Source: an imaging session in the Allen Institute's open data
# Inhibitory cells in visual cortex hold the position of stripes that the mouse ignores

A mouse early in training sat for an hour in front of a motionless striped pattern. Every nine seconds or so the stripes turned through a right angle, and a prompt lick would have earned water. The mouse let more than nine in ten of these chances pass.

The inhibitory neurons of its primary visual cortex registered nearly all of them. They gave a brief burst at the change, and then many settled at a level that depended on where the light and dark stripes lay. As many cells distinguished two placements of the same horizontal stripes as distinguished horizontal from vertical, and the pattern lasted for tens of seconds. It rode on a much larger signal set by the animal's own activity. When the mouse rested, a third of the cells slowly fell quiet, while a small group, mostly near the surface, slowly became more active.

## The circuit and the experiment

Inhibitory neurons release GABA and regulate when, and on which part of the cell, their excitatory neighbours can be driven. From other work, parvalbumin cells mainly inhibit cell bodies, somatostatin cells inhibit dendrites, VIP cells inhibit other inhibitory cells, and neurogliaform cells spread slow inhibition through layer 1. They are often described as broadly tuned, because they pool input from many differently tuned neighbours.

In this four-month-old female, the calcium indicator jGCaMP8s was targeted to all inhibitory classes, so the class of any one cell is unknown. A two-photon microscope followed a column 400 µm wide at eight depths, from 36 to 302 µm, about 11 times a second. That spans roughly layer 1 to the bottom of layer 2/3. The account rests on 628 cell bodies, each counted once. Activity is given as percentage change from baseline fluorescence (ΔF/F).

The mouse was water-restricted and head-fixed on a running wheel. The task was the first stage of change-detection training in which water must be earned. Static, full-screen gratings replace one another with no blank between them, and a premature lick postpones the change. A free drop comes with the first five changes and after ten consecutive misses (Groblewski et al., 2020). There were two horizontal and two vertical gratings. The members of each pair differ by a half turn, which in the published design amounts to swapping the light and dark stripes. The images were not available, so this reading, like the names horizontal and vertical, rests on the protocol and on convention.

Of 320 changes, 29 came with free water. The mouse answered 25 of the other 291, only modestly more than its spontaneous licking would have achieved. It answered none of the 174 that came more than 15 seconds after its last lick. It fidgeted or licked for 39% of the hour but hardly ran, advancing a net 7 metres.

## Cells keep reporting where the stripes are

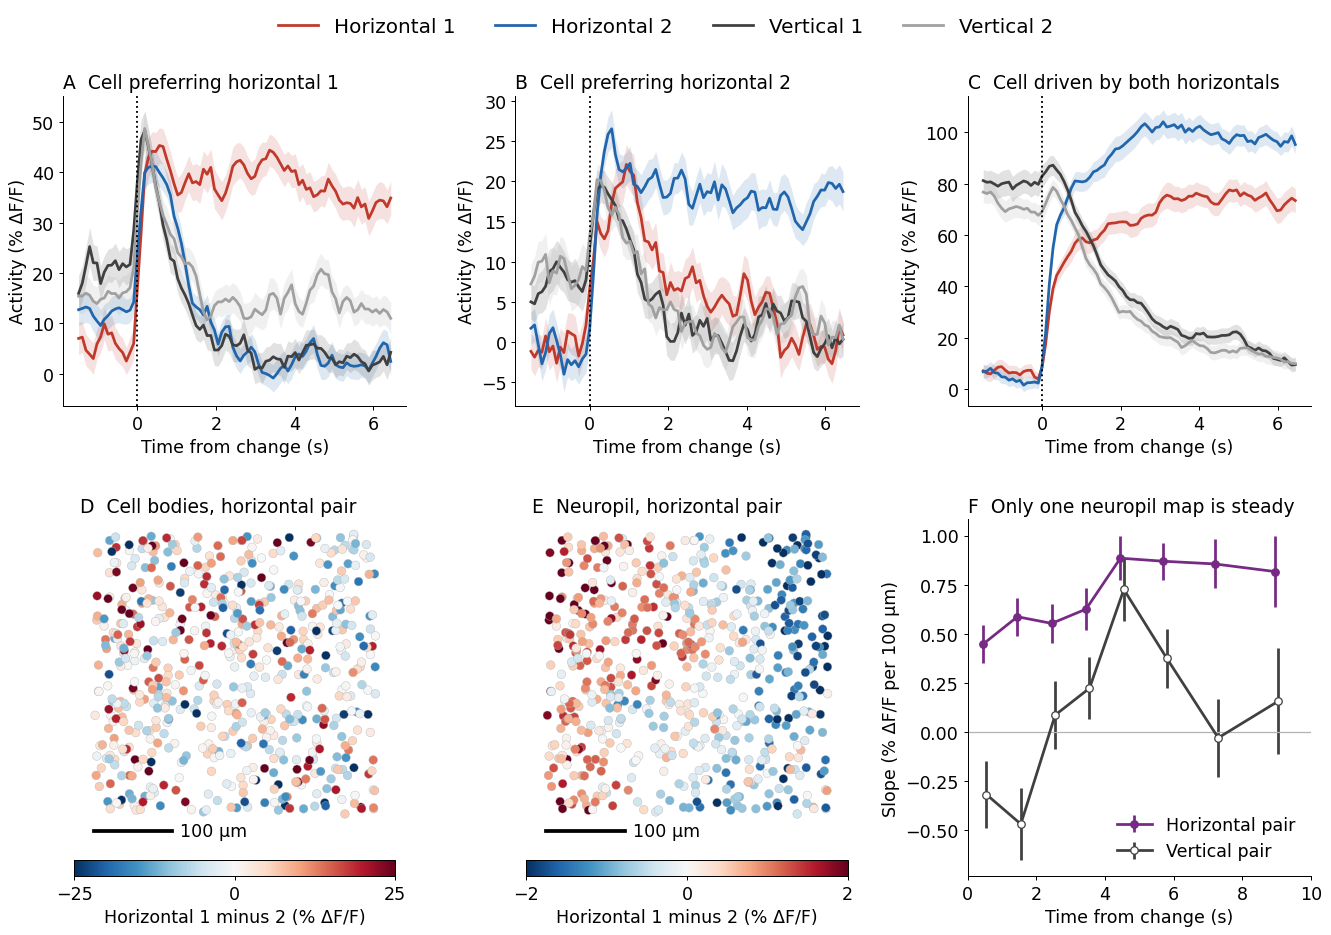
Panels A to C show three of the most selective cells. The first two burst at every change, whichever grating arrives. Within two seconds each drops back for three of the gratings and stays high for the fourth. The third cell is driven by both horizontal gratings.

Weaker versions of this were common. Between 3 and 6.5 seconds after a change, with movement and licking allowed for, 340 cells (54%) distinguished horizontal from vertical. Another comparison gave almost the same count: 339 cells distinguished the two horizontal gratings from each other, by a median of 12% ΔF/F. Only 109 distinguished the two vertical gratings. In all, 372 cells (59%) were sensitive to stripe position, where shuffled grating labels typically gave none. The horizontal position preferences agreed between the two halves of the hour (correlation 0.69).

The two kinds of preference were distributed differently. Orientation was lopsided, with 284 cells favouring horizontal and 56 vertical. Position was nearly balanced, with 184 cells favouring one horizontal grating and 155 the other. Swapping light for dark therefore mostly changes which inhibitory cells are active.

The likely mechanism is that each cell receives unequal input from pathways signalling light and dark at its spot in the visual field. Under a stationary stripe, that imbalance becomes a steady drive. Parvalbumin cells are known to be wired preferentially with excitatory cells whose responses resemble their own (Znamenskiy et al., 2024), which would help such a bias survive pooling. With only four gratings, sensitivity to an edge cannot be separated from sensitivity to local brightness. Even the apparent preference for horizontal could reflect where these particular stripes fell.

## The fibres carry a map that single cells obscure

Neighbouring cell bodies often disagreed (panel D above). Selective cells within 50 µm of each other preferred opposite horizontal gratings in 46% of pairs, against 52% for cells more than 150 µm apart. Location in the cortex explained only 2% of the variation in their preference.

The neuropil, the mesh of inhibitory axons and dendrites around each cell, was orderly (panel E, shown relative to the signal shared across each depth). Its preference between the horizontal gratings shifted smoothly from one side of the field to the other, by 0.8% per 100 µm. This slope explained 51% of the variation and pointed the same way, within 13 degrees, at all eight depths. It appeared within a second, was still there after ten, and did not need movement.

The vertical pair gave no steady map (panel F). A slope roughly at right angles to the first emerged four to six seconds after the change. But it had pointed the opposite way at one second, was gone by seven, and was not detectable when the mouse kept still.

The horizontal slope probably reflects the cortical map of visual space, with the two sides of the field viewing different parts of a stripe, although that map was not measured here. The slope did not follow the brightness of the tissue, as screen light leaking into the microscope would. Cell bodies leaned in the same direction, but their individual differences were far larger. The neuropil probably averages over many cells, cancelling those differences and leaving a faint imprint of the stripes.

## The pattern lasts, and movement blurs only part of it

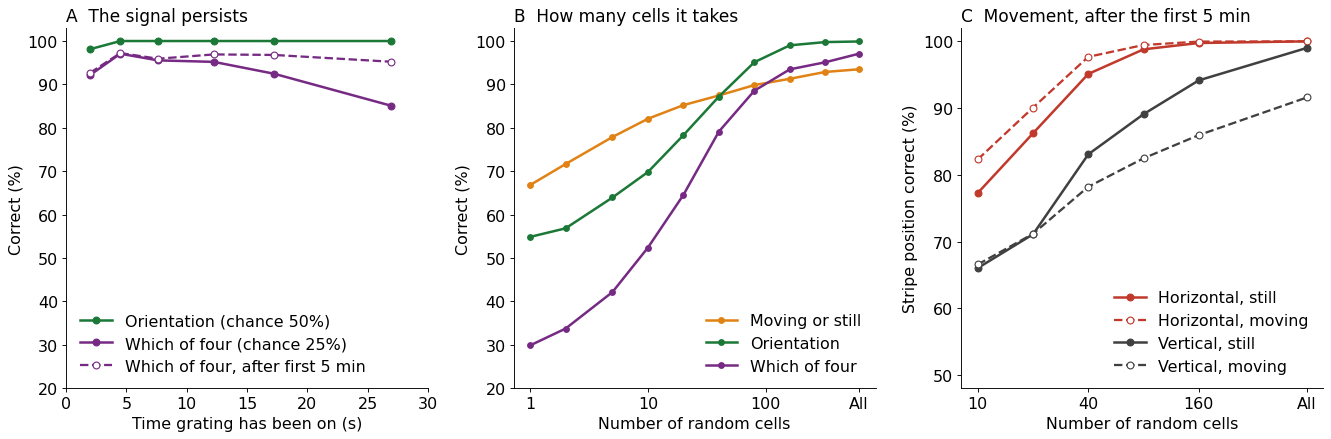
One second of activity from all the cells identified which of the four gratings was showing in 97% of held-out cases, three to six seconds after its arrival. The same readout was still 85% correct beyond 20 seconds, in the 22 presentations that lasted so long. Nearly all of that decline came from the first five minutes, when the mouse was seldom still; in the 16 later presentations, accuracy beyond 20 seconds was 95%. Orientation alone stayed above 99% (panel A). A static image did not fade from this population.

The information was thinly spread (panel B). Ten random cells identified the grating 52% of the time, against 25% by chance, and 80 cells reached 89%. Ten cells chosen for their selectivity on other trials reached 84%. Behaviour took fewer random cells: ten told moving from still with 82% accuracy, but gave only 70% for orientation.

Movement affected the two pairs differently. For vertical stripes, the full population reported position almost perfectly while the mouse was still, and with 83% accuracy while it moved. More than half of those errors fell in the opening minutes, where movement cannot be separated from settling in. Afterwards the loss was smaller, from 99% to 92% (panel C). For horizontal stripes the readout was perfect in both states. The contrast held when fewer cells made the two problems similarly hard: movement lowered vertical accuracy from 89% to 83% and raised horizontal accuracy from 86% to 90%.

Eye movements offer a simple explanation. Head-fixed mice make mainly horizontal saccades, averaging about 12 degrees, when they try to turn their heads (Meyer et al., 2020). A sideways shift carries a receptive field across vertical stripes but merely slides it along horizontal ones. This remains a hypothesis, because no eye position was available here.

## Ignored changes reach the cortex, most strongly at depth

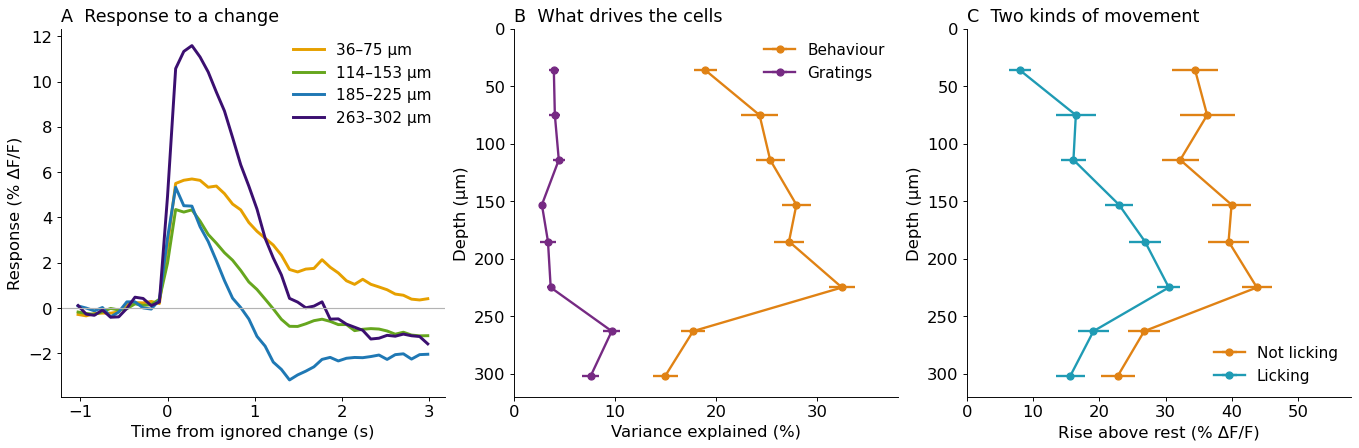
On the 266 missed changes, 370 cells (59%) rose within the first 0.6 seconds and 44 (7%) fell. Among those that rose, the average response peaked at 11% ΔF/F and had halved by about 1.1 seconds. It did not need movement: 326 cells still rose on the 132 changes around which the mouse was motionless. Its size was about the same in still and moving states, and early and late in the hour.

The population signalled 95% of the missed changes on single trials, with 3% false alarms. The mouse's failure therefore did not come from an absence of signal in visual cortex.

The response stepped up between 225 and 263 µm (panel A). In the two deepest planes 77% of cells responded, against 46–59% in the shallower bands, and the average peak was 12% against 4–6%. Sensitivity to stripe position was also commonest there, at 72% of cells, compared with 41% at 36 µm. Closeness to layer 4, the main target of the thalamus, is a plausible reason. A greater share of parvalbumin and somatostatin cells at depth is another.

Responses were larger on the 25 answered changes, about 15% against 10%. That need not mean better perception. The same cells rose by 9% ahead of spontaneous licking with no change on the screen, more than enough to account for the difference.

## Behaviour is the larger signal, and licking differs from fidgeting

Nine in ten cells (567) were more active when the mouse moved, and only 22 were less active. Mean activity rose from 14% to 35% ΔF/F. A single shared fluctuation accounted for 34% of the population's variance. Wheel movement, licking and rewards together predicted 24% of the average cell's variance beyond what the gratings predicted, whereas the gratings added 5%. Behaviour's share peaked at 32% at 225 µm and dropped to 15–18% in the more visual planes just below (panel B above).

Free water showed how long such activation can last. When a drop reached a resting mouse (19 occasions), the first 0.4 seconds looked like any other change. Ten to twenty seconds later the population was still 25% ΔF/F above its starting level, compared with 7% after unrewarded changes. The mouse also moved and drank, so this is not evidence for a reward signal as such.

Unexpectedly, licking was not the most activating state. At the same average wheel speed, about 3 cm/s, cells were more active when the mouse fidgeted without licking (panel C above). The gap was widest near the surface. At 36–75 µm, activity stood 35% ΔF/F above rest during fidgeting but only 13% above it during licking. At 263–302 µm the figures were 25% and 18%. The gap survived allowance for recent movement and time in the session, and it remained when the licks brought no water. Licking appeared to shift the brain slightly, but the neuropil was also less active during licking, which argues against cell bodies simply slipping out of focus.

Acetylcholine is a likely contributor to the general rise. Cholinergic axons in cortex stay active through locomotion and long pupil dilations (Reimer et al., 2016), and many inhibitory types carry receptors through which it excites them. One guess about the licking result is that superficial cells follow restlessness or alertness more than movement itself, and that licking is a comparatively calm state.

## During rest, one group fades and another climbs

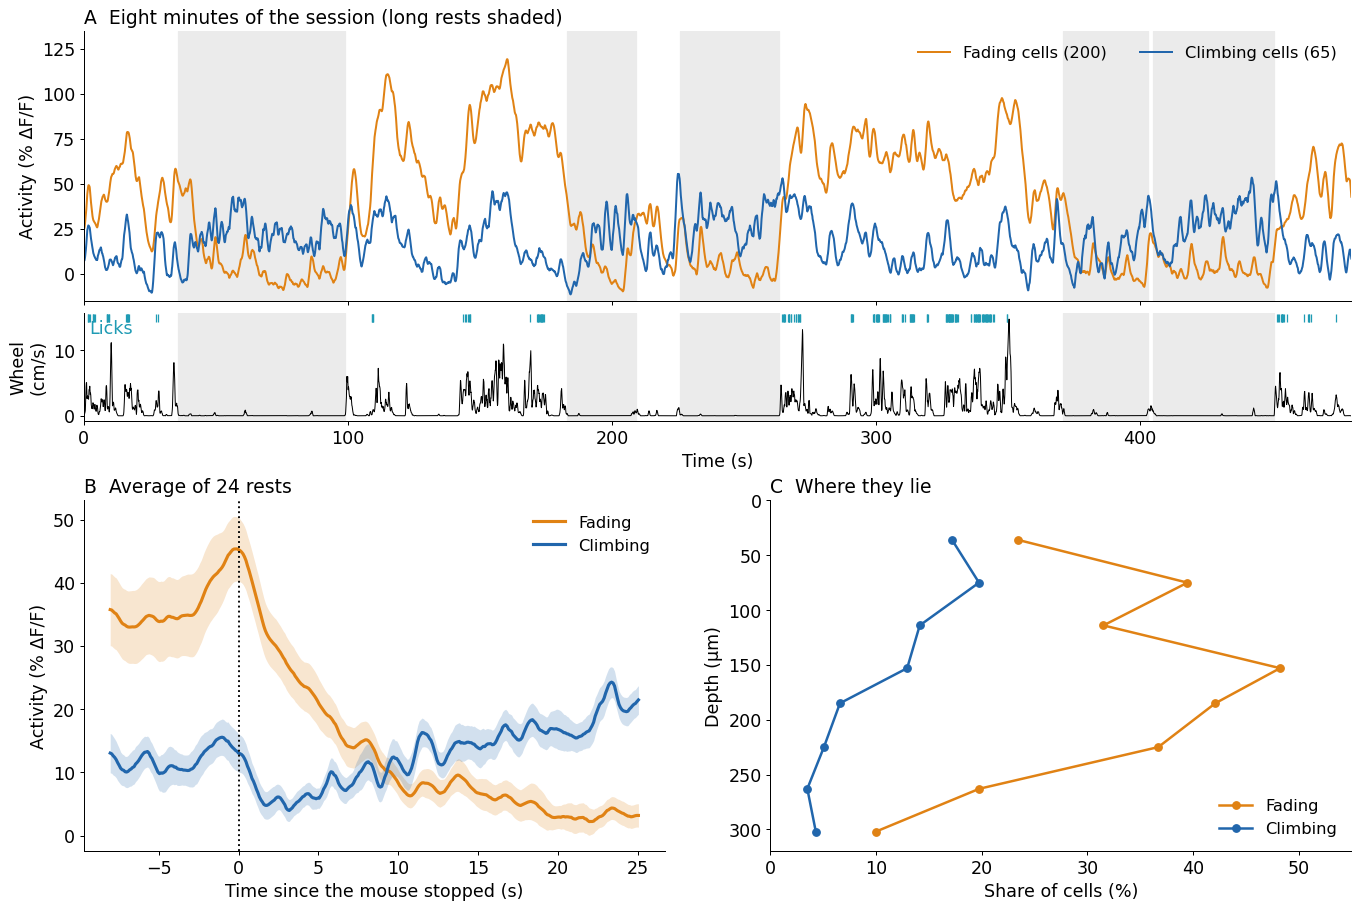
The mouse's disengagement provided 24 rests longer than 26 seconds. Between the early part of a rest (2–7 seconds) and the later part (18–25 seconds), 200 cells (32%) lost activity. They declined with a time constant of about 6 seconds, much more slowly than the burst after a grating change, so the indicator's decay is an unlikely sole cause.

Another 65 cells (10%), at the other end of a continuous range, did the opposite. They dipped just after movement ended and then climbed for some 20 seconds. In rests not used to select them, they went from about 7% to 19% ΔF/F, and they rose in 22 of the 24. The two groups' averages crossed about nine seconds after the mouse stopped (panel B).

Climbing cells were mostly superficial (panel C). They made up 16% of cells down to 153 µm and 5% below that. They were mingled with fading cells, and their own raw fluorescence rose about ten times as much as the neuropil around them. A general brightening of the tissue cannot explain this. Nor can the sequence of gratings, since 63 of the 65 still climbed once average grating responses were set aside.

The groups also differed visually: 75% of climbing cells were excited by a grating change, against 32% of fading cells. But climbing cells were not simply cells that prefer rest. They jumped briefly by a further 9% ΔF/F when movement resumed, and on average they were as active during movement as late in a rest. Their low point was the first few seconds after activity ended.

That shape suggests two opposing influences, a quick excitation during movement and a slower suppression that outlasts it. The fading cells could supply the suppression, or both groups could be responding to the same waning neuromodulator. Bugeon et al. (2022) found that most VIP types are more active during running, while parvalbumin basket cells, one neurogliaform subtype and a putative layer 1 VIP type are among those that prefer quiet states. Those are candidates for the two groups, although activity alone cannot assign them. In either case, a mouse that has been still for three seconds and one that has been still for twenty have different inhibitory cells at work.

## Few cells follow nothing, and activity swings even at rest

Seventy cells (11%) showed neither a response to the change nor a preference among gratings. They made up 9–18% of cells down to 225 µm and only 2–4% deeper. They were not silent: 64 of them followed movement, leaving six cells, 1% of the population, tied to nothing measured. Four gratings are a narrow test, and other images might have driven them. Cells that were never active may also have escaped detection.

The population fluctuated even when the mouse was still and the grating unchanged. At 17% of such moments, its mean rose as much as it did after a typical change. The cells that led these swings overlapped only weakly with those that responded to changes (correlation about 0.25 across cells). That may be why the full population could tell a real change from a spontaneous swing.

The screen showed no grating for only about 20 seconds at each end of the session. Pairs of cells that fluctuated together then tended to do so under gratings too, though the match (0.43) was weaker than for equally short stretches with a grating (0.69). In a single 12-second stretch of stillness after the last grating, the shared fluctuation shrank to about 40% of its usual size, smaller than in any of 86 still stretches with a grating. The image may help to keep the swings going, but one episode cannot show this. It followed an unusually vigorous bout of movement, and mean activity was still 26% ΔF/F against a usual 10%, so lingering arousal is another candidate.

## What this session can and cannot say

These results come from one column of cortex in one mouse on one day. They show inhibitory cells carrying a brief signal of change, a lasting signal of stripe position and a slow signal of behavioural state, weighted differently with depth. They cannot show what learning will do to these signals, or how much inhibition the excitatory cells actually received. Without pupil or eye measurements, arousal and gaze remain inferences. What is clear is that this cortex already distinguished both the gratings and their changes while the mouse was making almost no use of either.

